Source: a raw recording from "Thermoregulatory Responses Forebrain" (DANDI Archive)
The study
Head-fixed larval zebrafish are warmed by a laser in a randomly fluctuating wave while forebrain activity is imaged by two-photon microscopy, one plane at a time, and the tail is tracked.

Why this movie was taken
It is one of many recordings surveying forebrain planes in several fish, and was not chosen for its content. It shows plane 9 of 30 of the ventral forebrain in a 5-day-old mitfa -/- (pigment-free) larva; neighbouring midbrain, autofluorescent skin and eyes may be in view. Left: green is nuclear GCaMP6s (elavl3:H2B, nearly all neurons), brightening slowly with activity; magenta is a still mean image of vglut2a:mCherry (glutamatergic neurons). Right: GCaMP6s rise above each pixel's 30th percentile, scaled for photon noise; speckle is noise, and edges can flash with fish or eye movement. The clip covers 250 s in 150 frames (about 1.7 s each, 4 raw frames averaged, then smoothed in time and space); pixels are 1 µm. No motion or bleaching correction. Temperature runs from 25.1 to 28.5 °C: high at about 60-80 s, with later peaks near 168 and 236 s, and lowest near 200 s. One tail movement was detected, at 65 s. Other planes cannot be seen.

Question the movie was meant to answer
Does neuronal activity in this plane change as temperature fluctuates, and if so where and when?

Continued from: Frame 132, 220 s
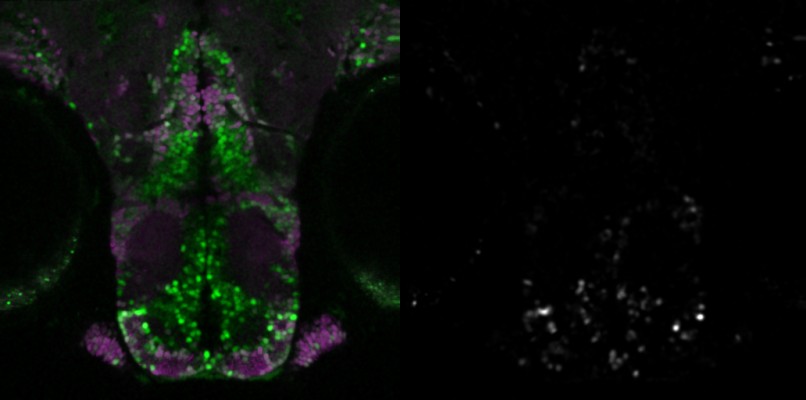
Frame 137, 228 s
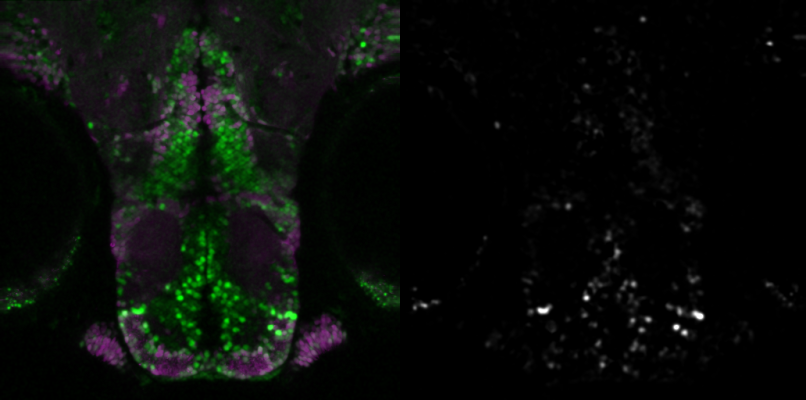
Both bulbs now sustain firing in small groups at their back outer corners as temperature climbs toward its 236 s peak, while the cooling-associated inner cells and the olfactory-epithelium nucleus fall silent. One bulb's corner cluster, active since about 205 s, stays bright and narrows to an adjacent pair. In the opposite bulb, the two outer nuclei persist, a third beside them brightens by 223-225 s, and a short row along the corner joins by 225-227 s. These groups were bright before the warming began, so neither cooling nor a change of plane created them. New neurons joining beside still-bright ones suggests ongoing local drive rather than indicator decay. Midline subpallial nuclei also rise from about 223 s, while front-midline bulb cells and the lateral telencephalic group fade.

By 227-228 s, weak, scattered signal spreads through the subpallium, one or both preoptic or prethalamic clusters and the posterior midline. It appears everywhere at once, and immobile landmarks such as neuropil borders and a lateral tract change with it. Rapid warming is therefore displacing the tissue, as at 57-65 s, and this signal cannot be read as a broad response to warmth.

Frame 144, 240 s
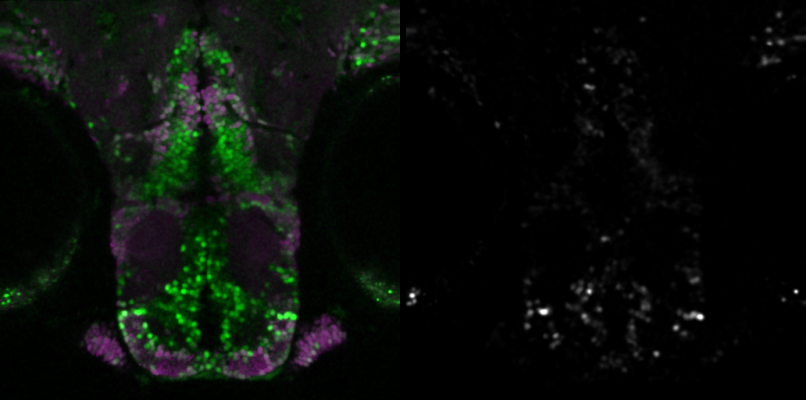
Rapid warming moves the tissue further through the imaging plane, so the apparent burst at 230-237 s is largely a change in which neurons are seen. Many nuclei appear on both sides of the bulb-subpallium border, at the front midline and in a row at the back of one telencephalic hemisphere, strongest around 232-235 s and fading by 240 s. At the same time others vanish, neuropil borders change shape, a lateral tract nearly disappears and the olfactory epithelium alters. Some of these nuclei were also seen at 57-65 and 164-168 s, again during warming, so they may be warming-responsive, but displacement alone could produce this pattern. By 240 s the usual plane is mostly restored.

Both back-corner groups remain bright throughout, so their activity is robust to the shift, although two outer nuclei beside one group dim from about 235 s. The cooling-associated inner cells and the olfactory-epithelium nucleus stay dark until about 238 s, when temperature starts to fall.

The nucleus that brightens beside the posterior glutamatergic midline group by 232 s, and the outer edge of one preoptic or prethalamic cluster, follow the same displacement. This third coincidence with a warm peak therefore does not strengthen the case for warmth sensitivity. The streaky flash behind both eyes at 235 s probably has the same mechanical origin.

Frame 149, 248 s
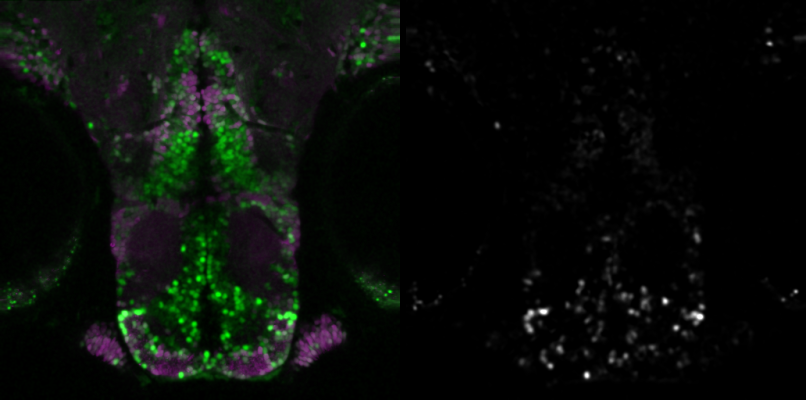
Neurons of the bulbs and subpallium enter a real new bout as temperature falls from 27.8 °C at 236 s to 26.3 °C at 248 s. Mostly vglut2a-negative inner-border nuclei strengthen on both sides from 242-243 s and are strongest near 245 s, with the olfactory-epithelium nucleus. These are largely the cells of earlier cooling bouts, not the nuclei seen at 230-235 s. A lateral telencephalic pair on one side rises with them, and front-rim and front-midline bulb nuclei follow from about 245 s. By 248 s one inner-border group is dimming while a nucleus across the midline has become bright, so recruitment is still shifting between cells. Both back-corner groups stay active throughout, and one spreads along its rim, consistent with persistent local drive.

The edge signal in one preoptic or prethalamic cluster weakens, and the posterior midline nucleus fades after the 236 s peak as the tissue settles. A faint outline around one neuropil suggests that some focus shift continues.

Over the recording, every broad inner-border bout has followed falling temperature by a few seconds, whether the fish was warm or cool. These cells, with one olfactory-epithelium neuron, look sensitive to cooling rate. Activity that appeared with warming cannot be separated from tissue displacement.

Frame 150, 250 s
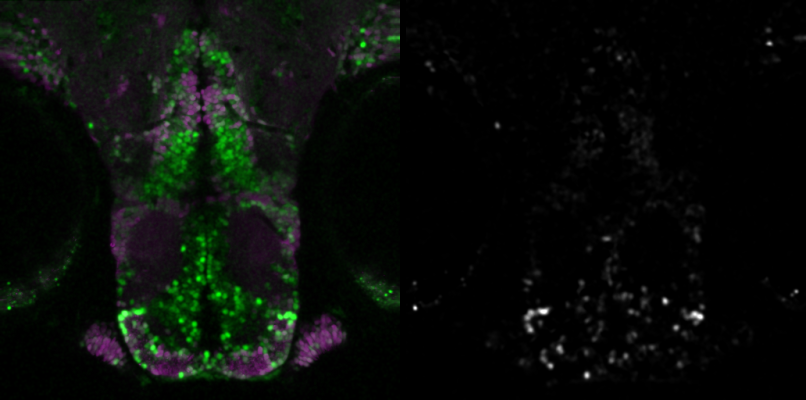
The bout begins to wane as cooling levels off and the recording ends. Many inner-border nuclei, the olfactory-epithelium nucleus and the lateral telencephalic pair dim, while no new group is recruited. Temperature is nearly flat at about 26.3 °C, so this fits the earlier pattern in which inner bouts stop when cooling stops. A loss within 2 s is within what nuclear GCaMP6s decay could give after firing slows, but one smoothed frame cannot establish a true ending.

Both back-corner groups remain the brightest, one losing a little signal, and a few nuclei at one bulb's front outer rim also hold. Outer cells outlasting the inner border again matches the loose order seen in several earlier bouts, probably because these ensembles have their own excitability or input.

The preoptic or prethalamic clusters show only faint speckle, slightly more on one side, where diffuse rises accompanied the stronger cooling bouts. The posterior midline stays weak after the 236 s peak, and its warmth sensitivity remains unproven.

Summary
The clearest activity in this plane follows falling temperature. Mostly vglut2a-negative neurons at the bulb-subpallium border, with other bulb and subpallial cells, brighten on both sides a few seconds after temperature starts to drop and fade when it levels off or rises. Their main bouts peak near 28, 46, 72, 88, 102, 117, 180, 201 and 245 s, with weaker ones near 12, 145, 159 and 220 s; all follow a fall, the weak ones sometimes a very small one. One nucleus in an olfactory epithelium, probably a sensory neuron, rises with the same bouts. One preoptic or prethalamic cluster, but not its partner, rises by about 15% in the strong bouts at 47, 117 and 181 s. Outer-bulb ensembles keep their own schedules: a rim group is still bright at 124 s, a pair persists around 141-156 s, and back-corner groups in both bulbs stay active from about 205-220 s to the end. During rapid warming (57-65, 164-168 and especially 228-237 s) other nuclei appear, but landmarks shift at the same time.

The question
Yes. Activity changes with temperature, mainly with cooling rate rather than absolute temperature. The mean signal of the bulb-subpallium border correlates with cooling rate at 0.70 with a lag of about 5 s; 95% of time-shifted comparisons stay below about 0.31. The olfactory-epithelium nucleus reaches 0.86. Bouts start while the fish is warm (67 s) or near its coldest (196-202 s), provided temperature is falling, and steady cold does not sustain them. In comparable planes of three other fish, one shows a similar relation in its front forebrain (0.59) and two do not, so this is not yet general. There is no constant-temperature control, so a cause is inferred, not shown. Many nuclei follow warming, but nearly all of them also follow displacement of the tissue, so warmth responses, including those of the posterior midline, cannot be judged here. Some midline activity at 67-70 s follows the tail movement at 65 s.

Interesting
1. A single olfactory-epithelium neuron appears to sense cooling, in step with the bulbs. In mice, the Grueneberg ganglion, an olfactory subsystem at the nose tip, contains coolness-activated neurons (PMC3765683), so a nasal cooling channel is conceivable in fish. The correlation is strong, but it is one cell, and nuclear GCaMP6s cannot show whether nose or bulb leads. Cooling pulses with fast imaging of both epithelia, before and after cutting the olfactory nerves, would test this.

2. Back-corner neurons in both vglut2a-rich bulb margins fire persistently late in the recording, through both cooling and warming. They could be mitral cells or interneurons held active by local excitation or sustained odour input. Persistence is fairly certain; identity and cause are not. Cell-type reporters and silencing of the olfactory epithelia would test this.

3. A vglut2a-containing population behind one eye, probably trigeminal ganglion but possibly midbrain, fires together at 167-173 s and decays over about 20 s without a detected tail movement. The nuclei stay in place, so the burst is real, but the warmer 60-80 s period evoked none. It may reflect touch, spontaneous firing or an unrecorded event. A trigeminal marker and repeated heat and cold pulses would distinguish these.

